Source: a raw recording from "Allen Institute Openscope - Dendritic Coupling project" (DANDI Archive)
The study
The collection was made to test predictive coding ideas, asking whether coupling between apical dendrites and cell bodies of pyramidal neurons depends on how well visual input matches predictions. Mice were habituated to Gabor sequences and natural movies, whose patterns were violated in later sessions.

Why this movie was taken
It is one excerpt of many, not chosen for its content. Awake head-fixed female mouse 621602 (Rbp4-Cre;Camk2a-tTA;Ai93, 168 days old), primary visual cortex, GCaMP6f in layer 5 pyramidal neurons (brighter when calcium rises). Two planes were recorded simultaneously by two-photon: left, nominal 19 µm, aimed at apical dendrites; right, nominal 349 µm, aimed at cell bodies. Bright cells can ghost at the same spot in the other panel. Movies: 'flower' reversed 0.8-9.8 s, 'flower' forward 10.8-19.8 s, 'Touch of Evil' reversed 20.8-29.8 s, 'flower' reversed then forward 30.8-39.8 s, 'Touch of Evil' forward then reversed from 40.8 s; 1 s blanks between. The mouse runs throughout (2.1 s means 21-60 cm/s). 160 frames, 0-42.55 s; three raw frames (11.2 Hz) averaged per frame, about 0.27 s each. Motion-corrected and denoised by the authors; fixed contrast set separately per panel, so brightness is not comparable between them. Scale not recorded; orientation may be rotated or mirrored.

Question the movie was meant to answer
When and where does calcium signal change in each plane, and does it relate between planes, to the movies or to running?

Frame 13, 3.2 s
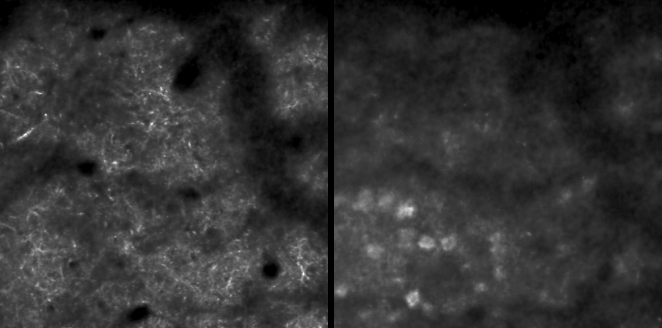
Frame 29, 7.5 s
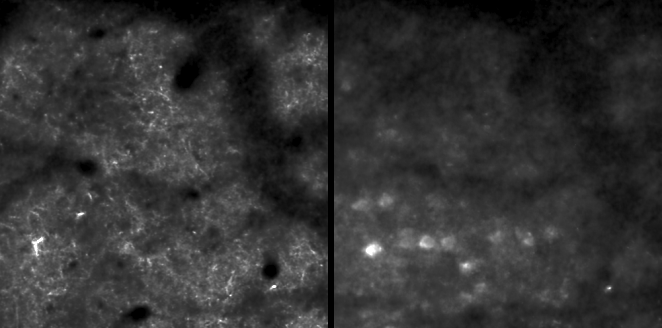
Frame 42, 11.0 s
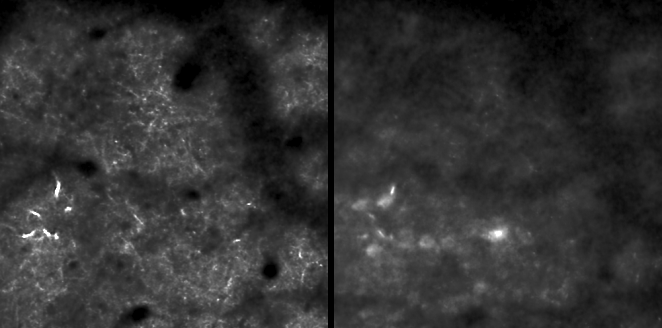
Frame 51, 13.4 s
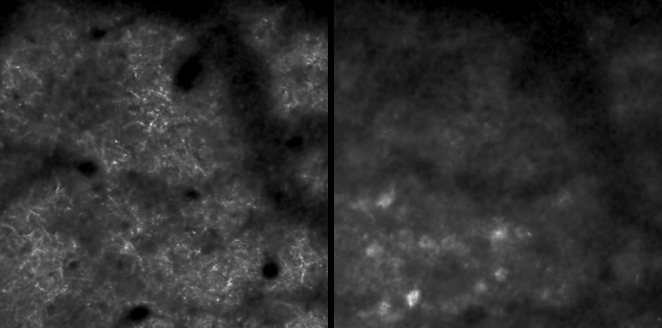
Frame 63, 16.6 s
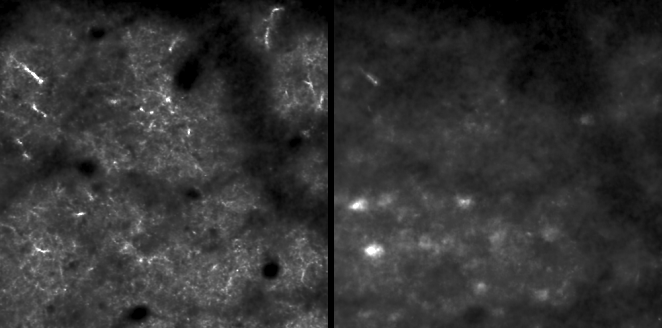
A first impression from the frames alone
One soma fires about 2.3-2.7 s after all four movie onsets that can be tested, despite different content or direction. Seen: it is strongly loaded at 3.2-3.5, 13.1-13.4, 23.0-23.5 and 33.2 s, about 10 s apart, in reversed flower, forward flower, reversed Touch of Evil and reversed flower. No matching tuft branch lights. Inference: the firing tracks elapsed time since onset, or a behaviour or eye movement repeating with it, rather than a scene. The fixed 10 s cycle cannot separate onset timing from an internal rhythm. An extra episode near 28 s weakens strict phase locking. Four repeats in one excerpt remain few.

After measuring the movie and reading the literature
Two neurons fire 2.2 seconds into four movies
In one 43-second recording from a running mouse, two deep cells of the visual cortex brightened about 2.2 seconds after each of four movie starts (three different film sequences, one shown twice), but nobody can yet say whether the start itself, the pictures or the mouse's own behaviour set that time.

What could not be tested comes first. The claim that firing follows elapsed time needs the whole-session trace, varied blanks, the stimulus frames, pupil position and fast running. None is in these files, so the cause stays open.

What is seen is solid. A deep cell body rises 2.19, 2.19, 2.19 and 2.14 s after four of four testable movie starts, and a smaller cell about 90 pixels away rises at 2.04-2.22 s. They are 2 of 60 spots tested. Against the best spot in shuffled data, the soma's consistency has p=0.0004 and the companion's 0.0018. But two of the four clips open with the same reversed flower. Counting that once leaves three sequences and p=0.033-0.037 for the soma, 0.063-0.068 for the companion. The pattern was also chosen by eye first.

The two spots are separate cells: three days earlier, under blank and Gabor viewing, they were uncorrelated (r 0.08), and here they part near 29 s. Still, they are tightly correlated in this clip, so they are not independent confirmations. Motion, bulk light, coarse running and crosstalk do not explain them, and no visible tuft branch follows them.

Several measurements go against simple onset timing. The soma fires again at 27.6-29.2 s and was already decaying as the clip began. In the same mouse two days earlier it did nothing at four onsets; yet it was silent throughout that clip, while 56 of 60 other spots there were active. That shows it is not a fixed onset response, but it cannot separate timing from content, and mouse state, movies and focus all differed. The companion changed weakly there at forward flower (p=0.07), which leans towards content.

Could processing make this? Averaging blurs timing to 0.27 s, and denoising probably smears faint ramps ahead of events, but neither places sharp rises at four onsets. Excerpting could flatter a lucky run. One hint points the other way: the soma shows its usual ramp before the clip's end, suggesting a fifth firing near 43 s. In other cells 23 of 31 such ramps were followed by an event and 8 were not.

A response tied to the movie cycle, sensory or behavioural, remains most likely at about 50%; content coincidence about 25%; chance or rhythm about 20%. The nearest opened paper, PMC13496207, shows elapsed-time information in layer 2/3 during passive stimulation, and PMC8397750 precise episodes in a repeated movie. A brief burst at about two seconds across three sequences in layer 5 was not found in the passages read.

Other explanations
1. Content coincidence (about 25%). For: V1 cells fire in brief episodes at fixed movie times (PMC8397750); trials 1 and 4 share their opening; with three distinct sequences p is only 0.033-0.037; a shared local light step cannot be ruled out without stimulus frames. Against: three sequences agree to one frame. rec_15983557 holds clips opening, by their names, with reversed Touch of Evil and forward flower and gave no soma response (-0.5 and 0.0 units), but the cell was silent there altogether, so this is weak. The companion's change at the forward-flower clip there was +10.4 (p=0.07 within the clip), which leans slightly towards content.
2. Chance or an internal 10 s rhythm (about 20%). The schedule never varies, so rhythm is inseparable from onset.
3. Eye movement, pupil or fidget as the trigger: part of the best explanation, untested. Coarse running shows no relation (r 0.09).
4. Artefact (under 5%): ghost, motion, splicing and bulk light are excluded. Processing, averaging and excerpting: denoising can smear an event over about 2 s before it, making faint ramps, but cannot place sharp rises at four onsets; averaging three frames limits timing to 0.27 s; a 42.55 s excerpt allows only four onsets and could by luck show a run that the session does not.
5. Prediction error: not supported; fires in forward and reversed clips, no tuft match.

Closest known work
Nearest: PMC13496207 (opened in passages): passive mice, visual and parietal cortex layer 2/3; stimulus-evoked dynamics with varied time constants carry elapsed time. Same: time since stimulus in visual cortex without a task. Differs: ramps relaxing from stimuli, layer 2/3, jittered intervals. What is left as new: a brief burst at about 2.2 s in two layer 5 cells across three natural-movie sequences, if it holds beyond this excerpt.
PMC8397750 (opened in passages): V1 layer 2/3 cells fire in episodes at precise times in a repeated Touch of Evil clip, with gain unstable over weeks. Same: precise episodes, changing strength over days. Differs: one clip, so time and content are not separated.
PMC10619982 (opened in passages): movie-fields in visual and hippocampal areas, with scrambled order as control; content-tied.
PMC9512619 (opened in passages): 47% of visual cortical neurons co-vary with fidgets; supports the behavioural rival.
PMC11289260 (abstract only): locomotion changes V1 response dynamics. PMC6296521 (abstract only): V1 responses depend on 1-7 s intervals.

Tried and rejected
- Crosstalk from the superficial plane: no matching pixel.
- Companion as a copy of the soma: rejected.
- Motion, bulk brightness, duplicate frames, coarse running: no relation.
- A plane-wide event at 2.2 s: 14 of 110 deep events fall in the 2.0-2.5 s bin, the highest bin, about 8 of them from these two cells; (51,201) joins in trials 3 and 4, and a spot at (50,306) is as consistent as the soma over trials 1-3 (r 0.80, p=0.022) but not over four (r 0.42 or less). Superficial events are few then, 4 of 338.
- My earlier claim that rec_15983557 shows gating by running or session: withdrawn as an argument about locking, because the soma was silent there. Running, session, movie set and focus all differ.
- My earlier chance estimate of about 0.01 is replaced by the family-wise shuffle.
- Slow build-up as anticipation: rejected; it precedes events of many cells.

